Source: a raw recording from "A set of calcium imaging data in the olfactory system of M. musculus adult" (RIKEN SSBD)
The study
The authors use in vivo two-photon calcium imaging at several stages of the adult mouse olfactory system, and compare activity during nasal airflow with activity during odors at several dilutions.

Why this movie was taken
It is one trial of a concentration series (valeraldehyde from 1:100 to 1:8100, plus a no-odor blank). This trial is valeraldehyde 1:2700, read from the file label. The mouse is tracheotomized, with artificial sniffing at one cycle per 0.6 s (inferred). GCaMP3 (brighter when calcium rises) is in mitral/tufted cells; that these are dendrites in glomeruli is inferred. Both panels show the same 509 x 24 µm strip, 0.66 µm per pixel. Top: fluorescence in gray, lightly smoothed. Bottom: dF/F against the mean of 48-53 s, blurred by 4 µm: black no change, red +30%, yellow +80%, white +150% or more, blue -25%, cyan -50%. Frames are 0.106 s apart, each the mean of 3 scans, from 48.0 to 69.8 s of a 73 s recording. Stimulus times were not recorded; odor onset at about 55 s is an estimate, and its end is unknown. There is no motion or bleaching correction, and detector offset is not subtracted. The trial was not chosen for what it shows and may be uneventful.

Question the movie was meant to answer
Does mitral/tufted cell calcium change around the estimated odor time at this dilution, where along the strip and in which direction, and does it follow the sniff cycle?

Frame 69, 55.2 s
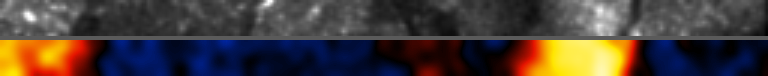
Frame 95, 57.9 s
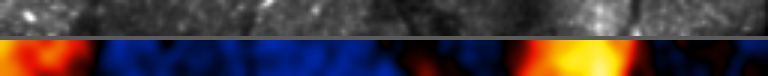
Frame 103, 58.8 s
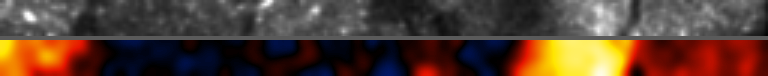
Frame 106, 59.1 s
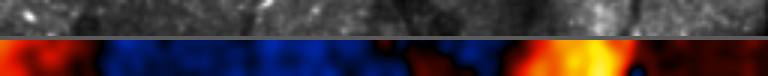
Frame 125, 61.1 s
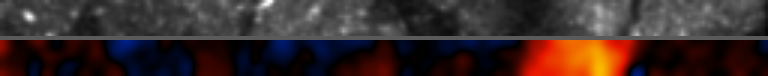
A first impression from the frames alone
Odor-time suppression starts and ends later in one airflow-driven glomerulus than in its immediate neighbour. Seen: at 55.4 and 56.0 s the left neighbour is clearly below baseline and the change stops at the dark gap. The patch nearer the middle is close to baseline then, and the notes give it near-normal peaks at 55.8 and 56.5 s. From about 56.7 to 60.4 s both sit below baseline on sampled frames. After odor the order repeats: the left neighbour is above baseline at 61.3 s and mixed at 61.5-61.7 s, while the nearer patch is still below at 61.5 and 61.7 s and is weaker at 61.8-62.3 s. Inference: the nearer patch follows the same course with a delay of about one to two sniffs at onset and one to three at the end. One pool of global inhibition acting equally and at once would not do this. Fast intraglomerular inhibition in one patch and slower interglomerular or neuromodulatory inhibition in the other could, as could different weak valeraldehyde excitation offsetting the inhibition. The earlier notes describe the pieces but not this shared delay.

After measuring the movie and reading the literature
Neighbor's suppression is interrupted, not delayed; release slightly later
In one trial at one odor dilution, two neighboring glomeruli in a mouse's smell center dimmed together on the first odor sniff, but one then recovered for two sniffs and was released about 0.4 seconds later at the end; its suppression did not simply run late, and a weak excitation by the odor may be the reason.

What is untested comes first: there is one trial per dilution and no pharmacology, receptor-terminal imaging or stimulus trace. Everything about cause is inference, and the claim covers one pair of patches in one mouse.

Both mid-left patches follow the 0.6 s artificial sniff. The first reader saw the left one dim at odor time while the nearer one stayed near baseline, then saw the left one brighten first after odor, and read a shared delay. The frames described are accurate; the delay at onset is not.

With the pre-odor sniff rhythm removed, both patches fall in the same frame, 55.09 s (z -3.9 and -3.6). When I delayed the left trace artificially by half a sniff to two sniffs, the same measure found the delay. The nearer patch then recovers for two sniffs (+0.03, 0.00) while the left stays at -0.17 and -0.13, outside anything in the same trial's pre- or post-odor cycles, before both sit near -0.08. This recovery appears in 1 of 5 movies and not in the one comparable trial, 1:8100. One sub-block of the nearer patch gives a later step fit, 55.55 s.

At the end there is a small lag, 0.4 s (95% 0.15-0.6), rather than up to three sniffs. It holds at three fit widths and is not seen within either patch, though one of the four cross-patch sub-block lags tested is not significant. At 1:8100 the lag has the same sign but is not significant.

The dilution series suggests a cause. At 1:8100 both patches are suppressed together; at 1:900 both are excited, the nearer one sooner and more strongly. The 1:2700 trial lies between. I infer that brief excitation of the nearer glomerulus cancels suppression for two sniffs, an option the first reader listed. Against it: a linear mix of the neighboring dilutions fits the onset poorly, and at 1:100 the left patch is the more excited.

One caveat could restore a late start. In the blank the nearer patch alone dips for exactly one sniff. If that is a valve or flow effect, the first-sniff dip at 1:2700 may be too. The sustained suppression from the first sniff at 1:8100 argues against a fixed delay, and the blank is not silent.

Frame averaging (three scans) limits timing to about 0.1 s but cannot create these differences; motion and saturation are too small.

The nearest paper opened, PMC11908152, describes glomeruli passing from suppression to excitation with concentration. PMC8059884 describes biphasic courses and ties most suppression to lower glutamate drive, so even synaptic inhibition is inferred here. The source paper was not retrieved. What remains new is a single-trial detail; it is no good evidence for two inhibitory clocks.

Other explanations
1. C's first-sniff dip is a valve or flow event and its real suppression starts about 3 sniffs late, about 15%. For: in the blank C dips for just that sniff (z down to -5.3) while B does not, of similar size (-0.10). Against: at 1:8100 the dip is larger (-0.18) and followed at once by sustained suppression. The blank is not clean: several regions including B respond, so its dip may be odor-driven. Cannot be settled without stimulus and flow traces.
2. Two inhibitory pathways with different lags (the first reader's lead), about 10%. For: sustained suppression in C from 57 s, release 0.4 s later. Against: same-frame first drop, no onset lag at 1:8100.
3. Single-trial fluctuation in C, about 10%. For: 1 of 1 trial. Against: far outside the pre- and post-odor range of the same trial, uniform across C.
4. Motion, bleaching, spill or averaging, about 3%. Drift is too small; bleaching cannot give a two-sniff recovery; the patch next to C on the right is flat or negative though one near x 435 is transiently positive. 
A single common inhibition with equal weight and no other input does not explain this trial.

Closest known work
Nearest opened: PMC11908152 (passages), two-photon imaging of mitral/tufted glomeruli across concentrations. Same: a class suppressed at lower and excited at higher concentration, explained by input excitation against intra- and interglomerular inhibition. Differs: awake mice, other odors, 1.2 s measurement windows, no sniff-by-sniff comparison of neighbors in the passages read. 
PMC8059884 (passages opened): glutamate and calcium in the same glomeruli. Same: inhalation-linked adapting, suppressive and biphasic courses. Differs: most mitral/tufted suppression accompanied by reduced glutamate drive; no paired onset/release lag in the passages read. 
PMC6367436, PMC12236928, PMC8578712, PMC4219419: listed by searches, not opened; leads only. 
Left as new: only the detail, in one trial, that near the crossover two neighbors split for two sniffs and release about 0.4 s apart.

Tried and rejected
Shifted-copy model: fails at onset; one sniff marginally best at offset. Injected delays of 0.32-1.16 s are recovered by the onset and offset measures, so the onset null is informative. Linear mix of other dilutions: weak at onset. Sub-blocks: uniform except one step-fit outlier in C. Sniff phase at 57-61 s v pre-odor: C +3 ms, but B +37 ms; cycle means are over whole cycles, so this phase change should matter little, though it was not modelled. Drift: too small. Blank as a clean zero: rejected. Averaging: each frame is the mean of 3 scans and lightly smoothed, so onset order within about 0.1 s cannot be resolved, but this cannot create a two-sniff (1.2 s) difference or a 0.4 s lag between patches averaged alike. The excerpt holds about 7 s before odor (11 sniffs) and cuts off the slow post-odor return at 69.8 s.

